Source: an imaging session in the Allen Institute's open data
# VIP cells on their second day with new pictures: images count during running, gaps count even at rest

VIP interneurons in mouse visual cortex are known to treat new and familiar pictures in opposite ways. New pictures excite them. Familiar pictures suppress them, and they become active when an expected picture fails to appear. The 15 VIP cells described here were recorded in the mouse's second session with a new set of pictures, and they showed features of both patterns.

Which features showed depended on what the mouse was doing. While it ran, most cells answered the pictures, and answered about three times more strongly when the picture changed. While it sat still, they barely answered most pictures, yet 14 of the 15 responded to a missing one. The population was also less uniform than the usual description of VIP cells as running detectors suggests. At least six cells rose and fell with running. Four others largely disregarded speed, fired in shared bursts, and fell quiet for about eight seconds after movement ended.

## The circuit and the experiment

VIP cells, named for the vasoactive intestinal peptide they make, are inhibitory neurons that mainly inhibit other inhibitory neurons. Their chief targets are somatostatin cells, which restrain the dendrites of excitatory pyramidal cells and inhibit VIP cells in return. An active VIP cell can therefore lift a brake on the local circuit. Other work shows that running recruits VIP cells (Pakan et al., 2016; Dipoppa et al., 2018) and that high-contrast stimuli tend to suppress them while driving somatostatin cells (Millman et al., 2020). The contrast between new and familiar pictures comes from mice performing an image-change task (Garrett et al., 2020).

The cells here lay 175 µm deep in layer 2/3 of primary visual cortex, in a 130-day-old female mouse, head-fixed on a wheel under a two-photon microscope. She had learned to report image changes using a different set of pictures. On this day the lick spout was withdrawn and there was no reward. For an hour, eight natural images appeared in repeating runs, each flash lasting 250 ms and followed by 500 ms of grey. The image changed 353 times, and 191 flashes were omitted. Five minutes of grey came before and after, and a short repeated film ended the session.

The mouse ran during 32% of the flashes, typically at about 8 cm/s, and rested during 61%. She alternated often, so each cell could be compared with itself in both states. Activity is given as the percentage rise in fluorescence of the calcium indicator GCaMP6f (ΔF/F), an indirect measure of firing. A large constant background makes these percentages too small, especially in dim cells. Ranges in brackets are 95% confidence intervals. All measurements come from this one session, and none of the proposed mechanisms was tested in it.

## 1. Two groups of VIP cells share one patch of cortex

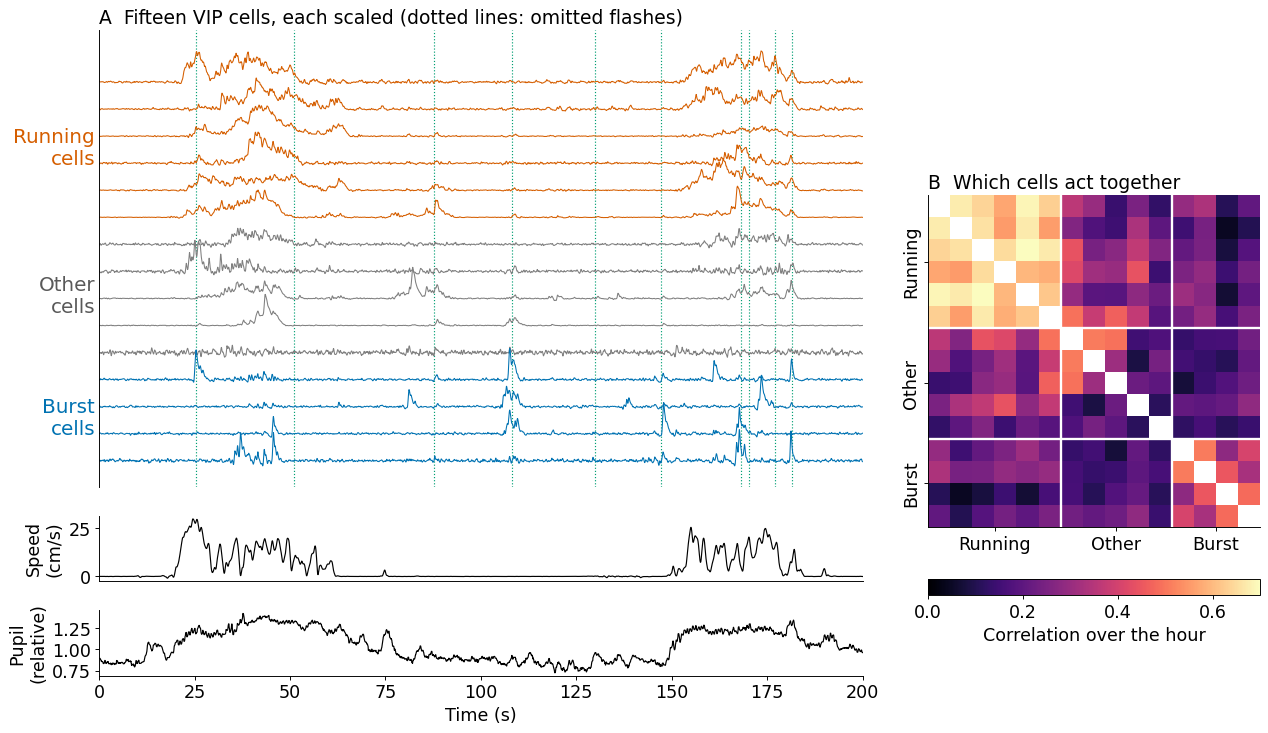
Six cells, called running cells here, produced long plateaus during locomotion (orange in the figure). They averaged 19% during running and 0.7% at rest, and each correlated with speed at 0.46 to 0.62. Four burst cells (blue) averaged 2.7% during running and 1.7% at rest, and their correlations with speed were only 0.00 to 0.13. Of the other five, two were probably running cells that faded from view, and three were intermediate or idiosyncratic.

The burst cells produced 111 large events in the hour, meaning moments when their average exceeded 15%. A typical burst lasted 0.7 s. When any one of the four was strongly active, another joined it 50 to 79% of the time, against about 13% by chance. The same four cells stood apart from the running cells in each half of the hour.

Pairs of running cells correlated at 0.63, pairs of burst cells at 0.41, and mixed pairs at 0.20. With speed, pupil size, omissions and brain motion accounted for, these values became 0.37, 0.38 and 0.16. Behaviour thus explains much of what binds the running cells and little of what binds the burst cells. No pair was negatively correlated, so the groups show no sign of competing.

Cells within 100 µm of each other correlated at 0.32, against 0.22 beyond 250 µm (p = 0.02 for the overall trend), but this weak trend disappeared without the burst cells. Three of those sat within 80 µm of one another and the fourth lay about 200 µm away, while running cells were scattered across the field.

A plausible explanation is that a widespread movement signal drives one group, while a more local source of excitation drives the other. Molecular subtypes of cortical interneurons differ in their state dependence and in their acetylcholine receptors (Bugeon et al., 2022), so the groups could be different subtypes. Fifteen cells cannot distinguish two types from the ends of a continuum.

## 2. Running cells take seconds to join a run

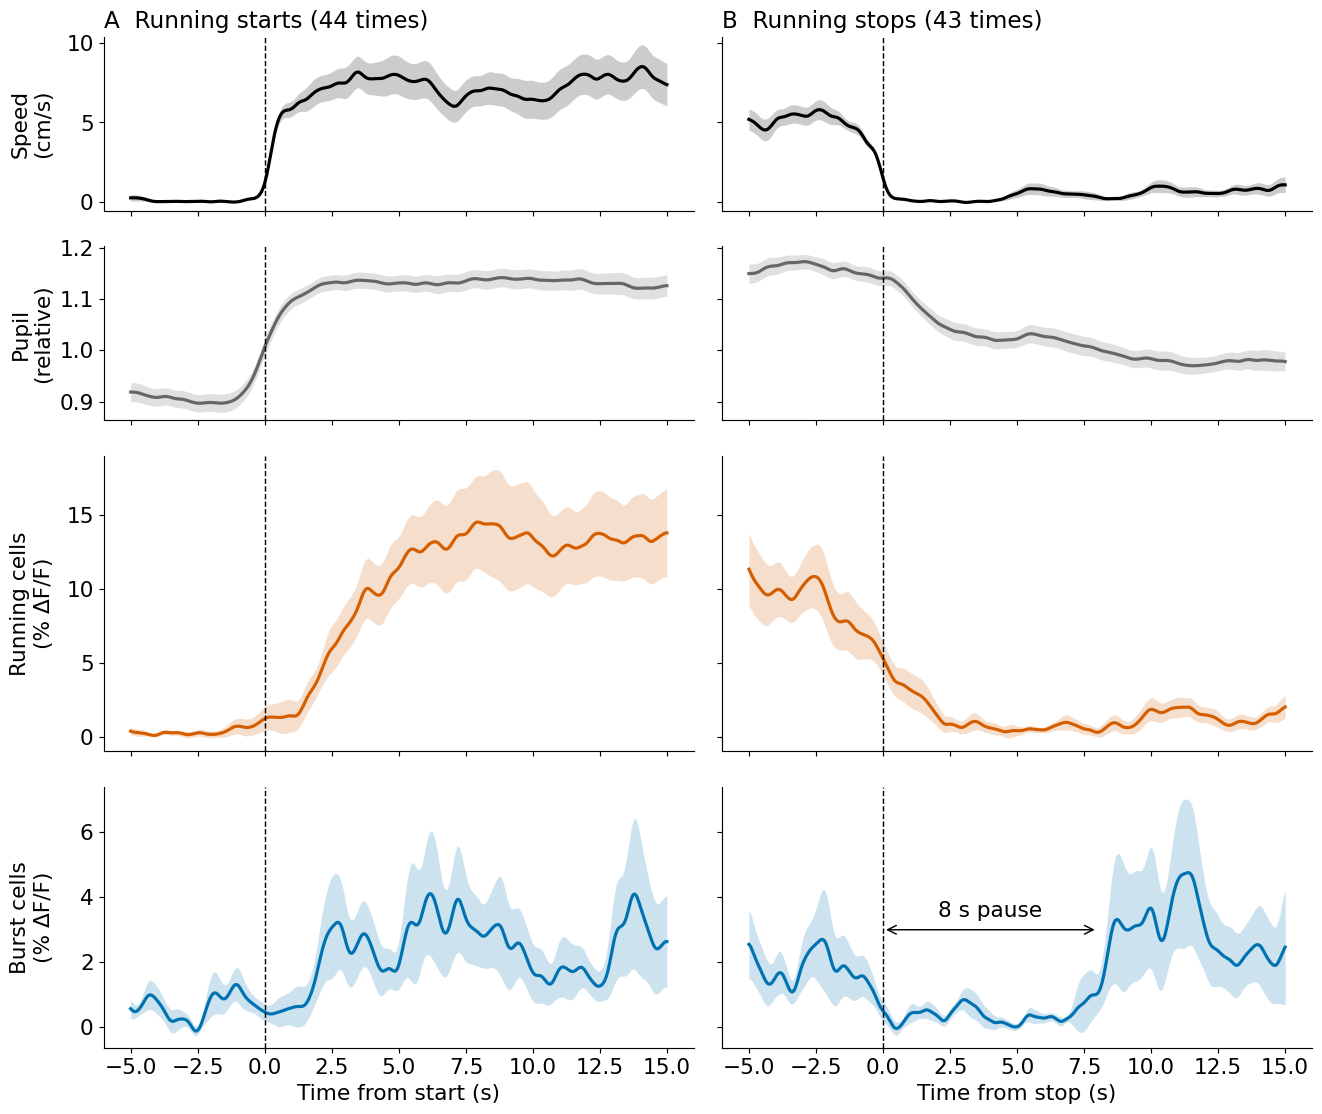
Across 44 starts, speed reached half its plateau in 0.3 s, and the pupil was half dilated at 0.1 s. The running cells needed 2.8 s (2.0 to 3.7), and kept climbing until about six seconds into the run. Their raw fluorescence gave a somewhat shorter delay of 2.1 s. At the end of a run they did not linger. They declined as the mouse slowed and had lost half their activity by the time the wheel stopped, whereas the pupil took 1.3 s longer.

Brief movements therefore largely passed them by. Movements shorter than three seconds widened the pupil by about 18% but brought the cells to a median of only 0.9%. Bouts longer than ten seconds, which were also faster, brought them to 13%. A wide pupil was not enough either. At matched pupil sizes, the cells averaged 7.5% during running and 1.6% at rest. During running, however, they were several times more active when the pupil was widest.

These cells thus report sustained locomotion, especially at high arousal, more than its onset. In other work, noradrenaline axons in cortex track quick pupil dilations, while acetylcholine axons stay active through long runs (Reimer et al., 2016). A gradual build-up of the effects of acetylcholine would fit the delay. The indicator responds weakly to low firing rates and may exaggerate it, but it is not simply too slow, since it followed single flashes within a few tenths of a second.

## 3. Burst cells pause after movement

The bottom right panel above shows an unexpected after-effect. Burst cells produced 2.5 bursts per minute during running and 2.0 per minute during settled rest. In the first eight seconds after movement ended, they produced about 0.5 per minute, just four bursts in nearly nine minutes of such time. Their mean activity was 0.4% during this pause and 2.1% later in rest (p about 0.01, allowing for the boundary having been chosen after seeing the activity).

All four cells paused, in both halves of the hour. The pause remained at matched pupil size, and it remained when omissions were left out. It was mainly an aftermath of movement, since the cells still averaged 1.5% in the eight seconds before a movement that ended a long rest. Bursts returned gradually, at about one per minute from 8 to 16 seconds, and the sharp rise in the figure comes from a few large ones.

One guess is that running supplies these cells with both extra excitation and extra inhibition, and that the inhibition fades more slowly. Another is that bursts need a resting pattern of network activity that takes seconds to return. In either case, a mouse that has just stopped has both groups of VIP cells turned down at once.

## 4. Running opens the cells to pictures

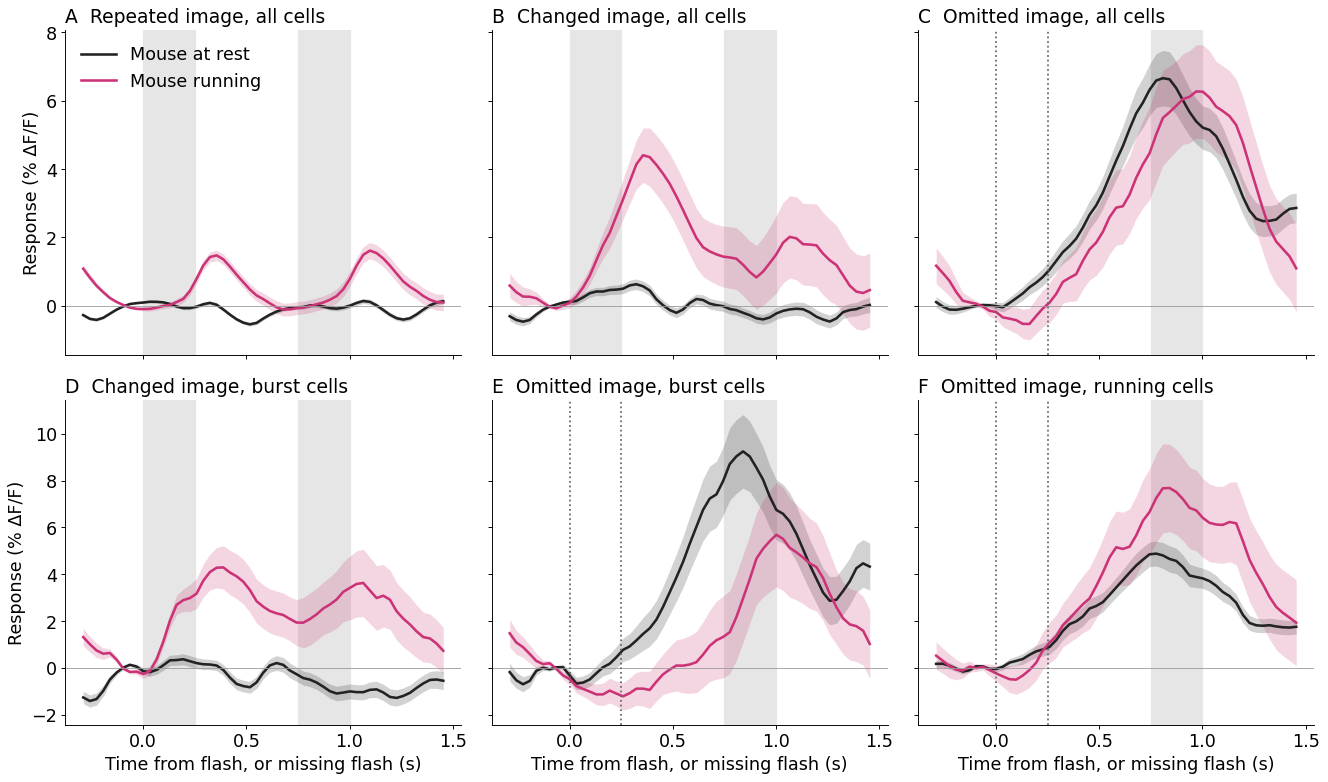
In the figure, grey bars mark flashes, dotted lines mark a missing flash, and shading around the curves is the standard error. During running, a repeated image raised the population by 1.3% (0.9 to 1.7), measured just after the flash. At least ten cells were excited and one was suppressed. At rest the same images gave −0.1%. No cell then averaged more than 1% in either direction, and the burst cells were slightly suppressed.

A changed image raised the population by 4.1% (2.7 to 5.8) during running and by 0.4% (0.1 to 0.7) at rest, a tenfold difference. Arousal probably contributed, since the running response grew from 2.3% with the smallest pupils to 6.3% with the widest. Yet at similar pupil sizes, running and rest still gave 3.1% and 0.6%. The mouse earned nothing for changes and did not measurably slow down for them. A minority of large responses raised the average, and the median change during running gave 1.5%, against 0.7% for a repeat.

Eleven cells peaked 320 to 390 ms after the onset of a repeated image, but calcium lags firing, and the two groups reached their peaks differently. Burst cells began rising 0.1 s into the flash. Running cells, on average, rose only after it ended. Four of them dipped while the image was on, although in two the dip also appeared during omissions and may be the previous response fading. A changed image raised the population during the flash itself.

One reading is that each picture delivers both excitation and inhibition, the latter perhaps from somatostatin cells. In running cells, inhibition would match or exceed excitation until a repeated picture ends. A changed picture would recruit fresh, unadapted excitatory neurons and tip the balance earlier. Running would then bring VIP cells close enough to threshold for that balance to show. Burst cells were gated too (panel D), so running can change what a cell responds to while changing its average activity little.

## 5. A missing picture gets through without running

At rest, an omitted flash raised the population by 5.1% (3.9 to 6.4) late in the gap, about twelve times the resting response to a changed image. Activity departed from its usual course about 0.2 s after the flash was due, and climbed until the next image arrived. It did so even in the quarter of rest with the smallest pupil (4.5%). During running the rise was 3.4% (0.7 to 6.1), not reliably different from rest. Running therefore does not simply multiply every response, as a pure change in gain or in indicator sensitivity would.

The similar averages hide a change in which cells took part. Running cells responded to the gap in both states, by 4.1% at rest and 5.5% during running. Burst cells gave 6.4% at rest but only 0.7% during running (p < 0.01). In the running mouse they rose by 4.3% when the picture returned, compared with 1.5% for an ordinary flash (panel E). Two of the four made this switch cleanly, marking the picture's absence in one state and its return in the other. A third merely responded less during running, and the fourth behaved much alike in both states.

At rest, gaps were an effective but unreliable trigger for bursts. Of 61 resting bursts, 24 began within about a second after an omission, in windows that covered only 6% of resting time. Yet only 18% of resting omissions set off a burst. Release from image-driven inhibition, followed by local amplification that only sometimes catches, would behave this way.

## 6. The gap response may be a release from suppression

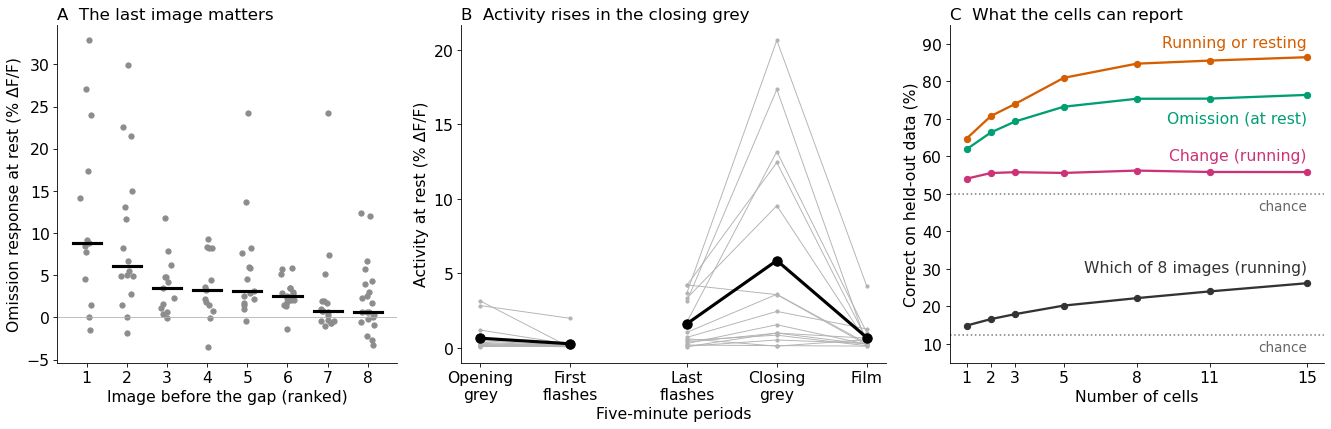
An omission response is tempting to read as surprise. Two observations here fit something simpler, without ruling surprise out.

First, its size at rest depended on which picture came before the gap (panel A, where dots are omissions and bars are medians). The median ranged from 0.7% after one image to 8.8% after another (p < 0.001). Time in the session, pupil size and preceding activity did not explain the difference. The image with the largest gap response also allowed the most resting activity during ordinary repeats, 2.8% against 0.1 to 0.5% for the others, as if it suppressed the cells least. With familiar images, VIP omission responses reportedly carry no information about the image (see Najafi et al., 2025). Here each image contributed only 13 to 21 omissions, the ranking of images repeated only loosely between halves of the session (rank correlation 0.43, not significant), and no effect was detectable during running.

Second, some cells stayed active long after any particular flash could have been expected (panel B, where thin lines are cells). Resting activity averaged 1.6% in the last five minutes of flashes, 5.9% in the five minutes of grey that followed, and 0.7% during the film. Pupil size was nearly the same throughout. Five cells supplied most of the rise. It was largest in the first half-minute, at 23%, but the remainder still averaged 3.7%, above any five-minute stretch of flashes.

Pictures may therefore hold resting VIP cells down, each leaving a different amount of inhibition or adaptation behind, while grey lets them recover. Electrical recordings in this task likewise found that firing in visual cortex ramps straight through the time of a missing image (Nitzan and Buzsáki, 2025). One result counts against grey being sufficient: the opening grey period produced only 0.6%. An hour of stimulation may have built up a rebound, although the focus also differed by then. A violated prediction of a particular picture could also give an image-specific response, and because the flash rhythm never varied, expectation cannot be excluded.

## 7. A few cells report state, but all fifteen say little about the picture

Panel C shows how well the cells' activity identifies single events in held-out stretches of the session. One randomly chosen cell distinguished running from rest 65% of the time, where chance is 50%. Five cells reached 81%, and all fifteen reached 86%, or 93% with each cell measured against its own drifting brightness. Omissions at rest were identified 62% of the time from one cell, 73% from five and 76% from all. During running, the late rise alone identified 62% of cases and the whole time course 72%.

The two groups are not cleanly separate channels for movement and gaps. The six running cells identified resting omissions better than the four burst cells did, 76% against 63%, probably because their smaller responses were steadier.

Image changes were barely detectable on single trials, at 56% even during running. The identity of the image could be read 26% of the time during running (33% from the whole time course) and 16% at rest, where chance is 12.5%. That accuracy was still rising at fifteen cells, while the readout of running had nearly levelled off by eight. This is the pattern expected if the cells share strong inputs about state and each receives a weak, somewhat different sample of visual input.

## What could mislead

Between the first and last twenty minutes of flashes, some cells' running responses grew several-fold while others shrank by half or more. This resembles plasticity, but each cell's resting brightness above its surroundings changed in step, by factors of 0.45 to 2.9 (rank correlation 0.80). The focal plane most likely drifted. Five of the six running cells brightened, and the group's running average went from 10% in the first half-hour to 27% in the second. Two unassigned cells that dimmed followed speed just as closely once their fading was allowed for. The two groups, the gating of picture responses and the resting omission response all appeared in both halves.

A faint trace of screen light in the recording confirmed stimulus timing to within one 32 ms frame, and the response sizes above come from moments when the screen was grey. The groups and the stimulus responses survived full subtraction of the surrounding tissue's fluorescence. Running cells were about as active when the brain moved little as when it moved more (18% and 20%).

## What this suggests about the circuit

In this mouse, VIP cells had two routes to activity. Sustained running slowly raised one group and let pictures excite most of the population. A break in visual input recruited nearly all of them even in a still animal. If they inhibit somatostatin cells as they do elsewhere, then the cortex would ease dendritic inhibition after new visual events mainly during locomotion, and after a loss of input in either state.

It is a guess that this mixture is a stage on the way from novel to familiar. Garrett and colleagues found that running did not explain their difference between new and familiar pictures, and a single passive session cannot separate growing familiarity from the absence of a task. It does show that, with the pictures held fixed, the same VIP cells can be driven by images in one state and mainly by their absence in another.

